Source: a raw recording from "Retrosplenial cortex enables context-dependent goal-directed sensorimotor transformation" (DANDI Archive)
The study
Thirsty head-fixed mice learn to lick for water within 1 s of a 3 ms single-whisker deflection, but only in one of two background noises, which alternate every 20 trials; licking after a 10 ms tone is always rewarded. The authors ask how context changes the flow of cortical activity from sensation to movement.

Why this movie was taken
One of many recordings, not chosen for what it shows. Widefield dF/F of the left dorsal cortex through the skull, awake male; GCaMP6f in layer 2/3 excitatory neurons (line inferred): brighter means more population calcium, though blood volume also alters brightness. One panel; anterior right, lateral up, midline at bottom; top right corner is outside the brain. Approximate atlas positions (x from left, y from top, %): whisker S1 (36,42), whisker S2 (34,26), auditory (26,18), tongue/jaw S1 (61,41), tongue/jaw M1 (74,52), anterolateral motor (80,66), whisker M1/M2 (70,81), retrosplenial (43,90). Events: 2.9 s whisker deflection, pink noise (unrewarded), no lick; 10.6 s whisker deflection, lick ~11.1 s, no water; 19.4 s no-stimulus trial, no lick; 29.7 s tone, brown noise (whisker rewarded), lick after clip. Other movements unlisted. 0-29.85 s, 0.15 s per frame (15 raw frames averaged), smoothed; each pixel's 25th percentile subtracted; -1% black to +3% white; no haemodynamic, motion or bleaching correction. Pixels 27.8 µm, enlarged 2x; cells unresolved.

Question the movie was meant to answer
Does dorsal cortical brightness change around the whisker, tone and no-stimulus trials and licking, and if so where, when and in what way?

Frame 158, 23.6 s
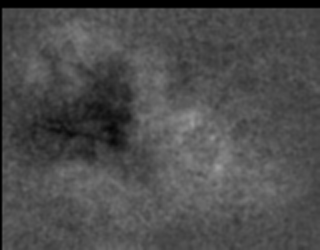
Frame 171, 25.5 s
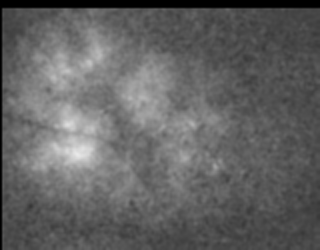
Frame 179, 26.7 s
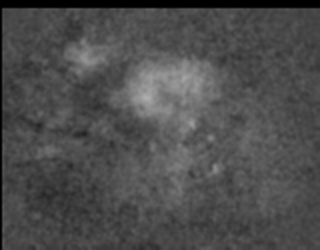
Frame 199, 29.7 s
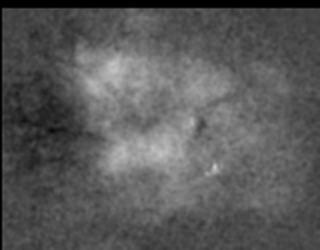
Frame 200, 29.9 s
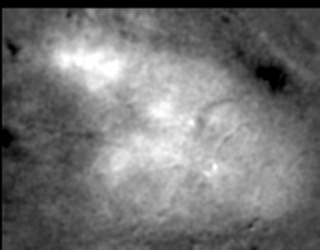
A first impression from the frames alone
Auditory cortex enters an isolated, second-long low state before a strong tone response. Auditory cortex goes from raised (24.9-25.5 s), with a patch still present at 26.7 s, to the display floor by 27.0-27.2 s. It is still dark at 28.1 and 28.9 s while limb S1 and frontal cortex are normal or slightly raised. It then saturates within about 0.15 s of the 29.7 s tone. No other low state is so confined to one modality. The noise is pink at 2.9 s and brown by the tone, so a noise switch could lie in this gap; that timing is a guess. If so, the context cue itself could be visible as sound-offset suppression or adaptation in layer 2/3. The low state could also enlarge the apparent tone response. A spontaneous pause after the earlier auditory activity, or local blood, would also fit.

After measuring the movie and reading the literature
Hearing cortex briefly goes dark before a tone
Once, in one awake mouse, a 2-4 mm² patch of hearing cortex brightened abruptly, then about two seconds later dimmed for roughly two seconds while most of the imaged cortex did not, before a tone; whether a background-sound change caused it or it was a spontaneous local pause cannot be settled from this clip.

The test that would decide the question, lining this event up with noise-switch times, could not be run, because the record gives none. What follows rests on one event in one mouse.

Auditory cortex does enter a low state before the tone. Its signal falls from +0.6% at 26.7 s to the display floor at 27.0 s, stays there until 27.9 s and climbs to -0.3% by 29.55 s. The dark patch spreads to about 4 mm² in 0.3 s, then shrinks around a nearly fixed centre. With the activity shared across cortex removed, it is the strongest of nine focal dips in the clip. None of the five other movies opened has its equal in both length and depth.

Parts of the first description do not hold. Whisker S1 and S2 are also mildly low at first, and the posterior dimming is a separate, later event. Other areas go dark alone: a small S1 spot at 5.7 s, and an S1 patch in the same mouse's second movie, within one noise block. Duration is what stands out; faster falls occur elsewhere. The tone response is not saturated, S2 and limb cortex reach higher levels, and they start rising one frame earlier. One tone cannot show that the low state enlarged it.

A second event was missed. At 24.75-24.9 s the same patch lights up abruptly, with nearly the centre and area of the later fall and of the tone response. The paper reports auditory activation within 100 ms of a noise switch, and the record implies a switch somewhere between 11.1 s and the tone. So 24.7 s is a better candidate than 26.7 s, but only a candidate: partly similar maps occur at 16.8 and 23.4 s, and the second movie has an uncued auditory rise.

Blood is not excluded. No correction was applied, and one GFP mouse gives an auditory residual dip of similar length and strength, mainly because the rest of its cortex rose. GFP changes look broad or trace vessels, whereas this dip lacks vessel texture, a measure weakened by clipping in some frames. That it is neuronal is my inference.

An ordinary spontaneous local low is most likely; a switch-triggered activation followed by a low is possible; direct suppression by a switch at 26.7 s is unlikely, since the paper reports the opposite sign. Sound-suppressed neurons and adaptation to new noise are already known. A second-long auditory low after a context switch was not found in the passages read, but the paper's transition figure could not be viewed.

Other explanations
1. Noise switch or other sound at about 24.7 s, then adaptation or undershoot (about 22%). For: sharp tone-like rise; paper reports auditory activation within 100 ms of transitions; the record implies a switch between the unrewarded lick at 11.1 s (pink) and the tone at 29.7 s (brown). Against: no switch time; a 2 s wait before an abrupt fall is not simple adaptation; similar maps at 16.8 and 23.4 s.
2. Switch at 26.7-27.0 s directly suppressing auditory cortex, the first reader's idea (about 8%). For: abrupt fall, slow recovery (about 0.4%/s); brown noise has less high-frequency energy than pink (inference; playback spectrum not seen). Against: the paper reports activation.
3. Blood volume (about 10%). For: no haemodynamic correction; GFP PB194 gives an auditory residual dip of similar z and length; 2 s of prior activation could be followed by blood increase. Against: the GFP changes look broad or vessel-shaped; dip frames lack the fine texture of the post-lick vessel dip (0.075-0.101 v 0.117-0.179; auditory baseline 0.078-0.097), though some of those dip frames are up to 32% clipped, which lowers texture; those least clipped (frames 180, 192-194, up to 9%) give 0.083-0.101.
4. Movement-related auditory suppression (about 5%): no face, whisker or running data opened; no skull-edge change seen at 26.85 s.
Enlarged tone response: not testable with one tone in the last frame.

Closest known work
Nearest opened: PMC13313688 (in passages), same dataset and same region: auditory activation at noise switches. It fits the 24.75 s rise, and is opposite in sign to suppression at a switch. Left as new: one second-long, area-wide auditory low, cause unknown.
PMC6555798 (opened in passages): human auditory cortex, noise change gives a transient peak (about 670 ms) and then suppression of noise features; differs in species, speech foreground and signal, and I read no absolute low state.
PMC9525174 (opened in passages): awake mouse auditory units with a sound-suppressed, mainly broad-spiking cluster and offset responses; single units, noise bursts.
PMC2214813 (opened in passages): unanesthetized rat auditory neurons, some tone-suppressed; 100 ms tones.
PMC4686423 (abstract only): local slow waves induced through thalamic reticular nucleus.
PMC12632314 (abstract only): induced local ON/OFF periods in awake mice.
PMC10499203 (abstract only): auditory activity suppressed during locomotion.

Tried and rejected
Not run, because the tools lack the data: alignment to switch times, face or running data, unclipped depth, tone gain across trials. Lamp flicker: rejected, outside-brain light flat. Vessel-shaped blood dip: not supported by texture, which does detect the post-lick vessel dip. Uniqueness by confinement: rejected. Dip extending into visual cortex: rejected, different time. Processing: the 25th-percentile subtraction only shifts each pixel and the -1% floor makes the flat black plateau and hides depth, so neither can create the 1.5% fall; 15-frame averaging limits timing to 0.15 s; the clip is one 30 s excerpt of about 145 in the session, so rarity over the session is unknown. Regression on the rest of cortex can itself create dips when the rest rises (RD054, PB194), but here the raw auditory signal falls. First residual scan and motion/tone script failed on coding errors and were rerun (17 → 22, 23). Literature searches for spontaneous awake auditory lows gave no direct match; they match titles and abstracts only.

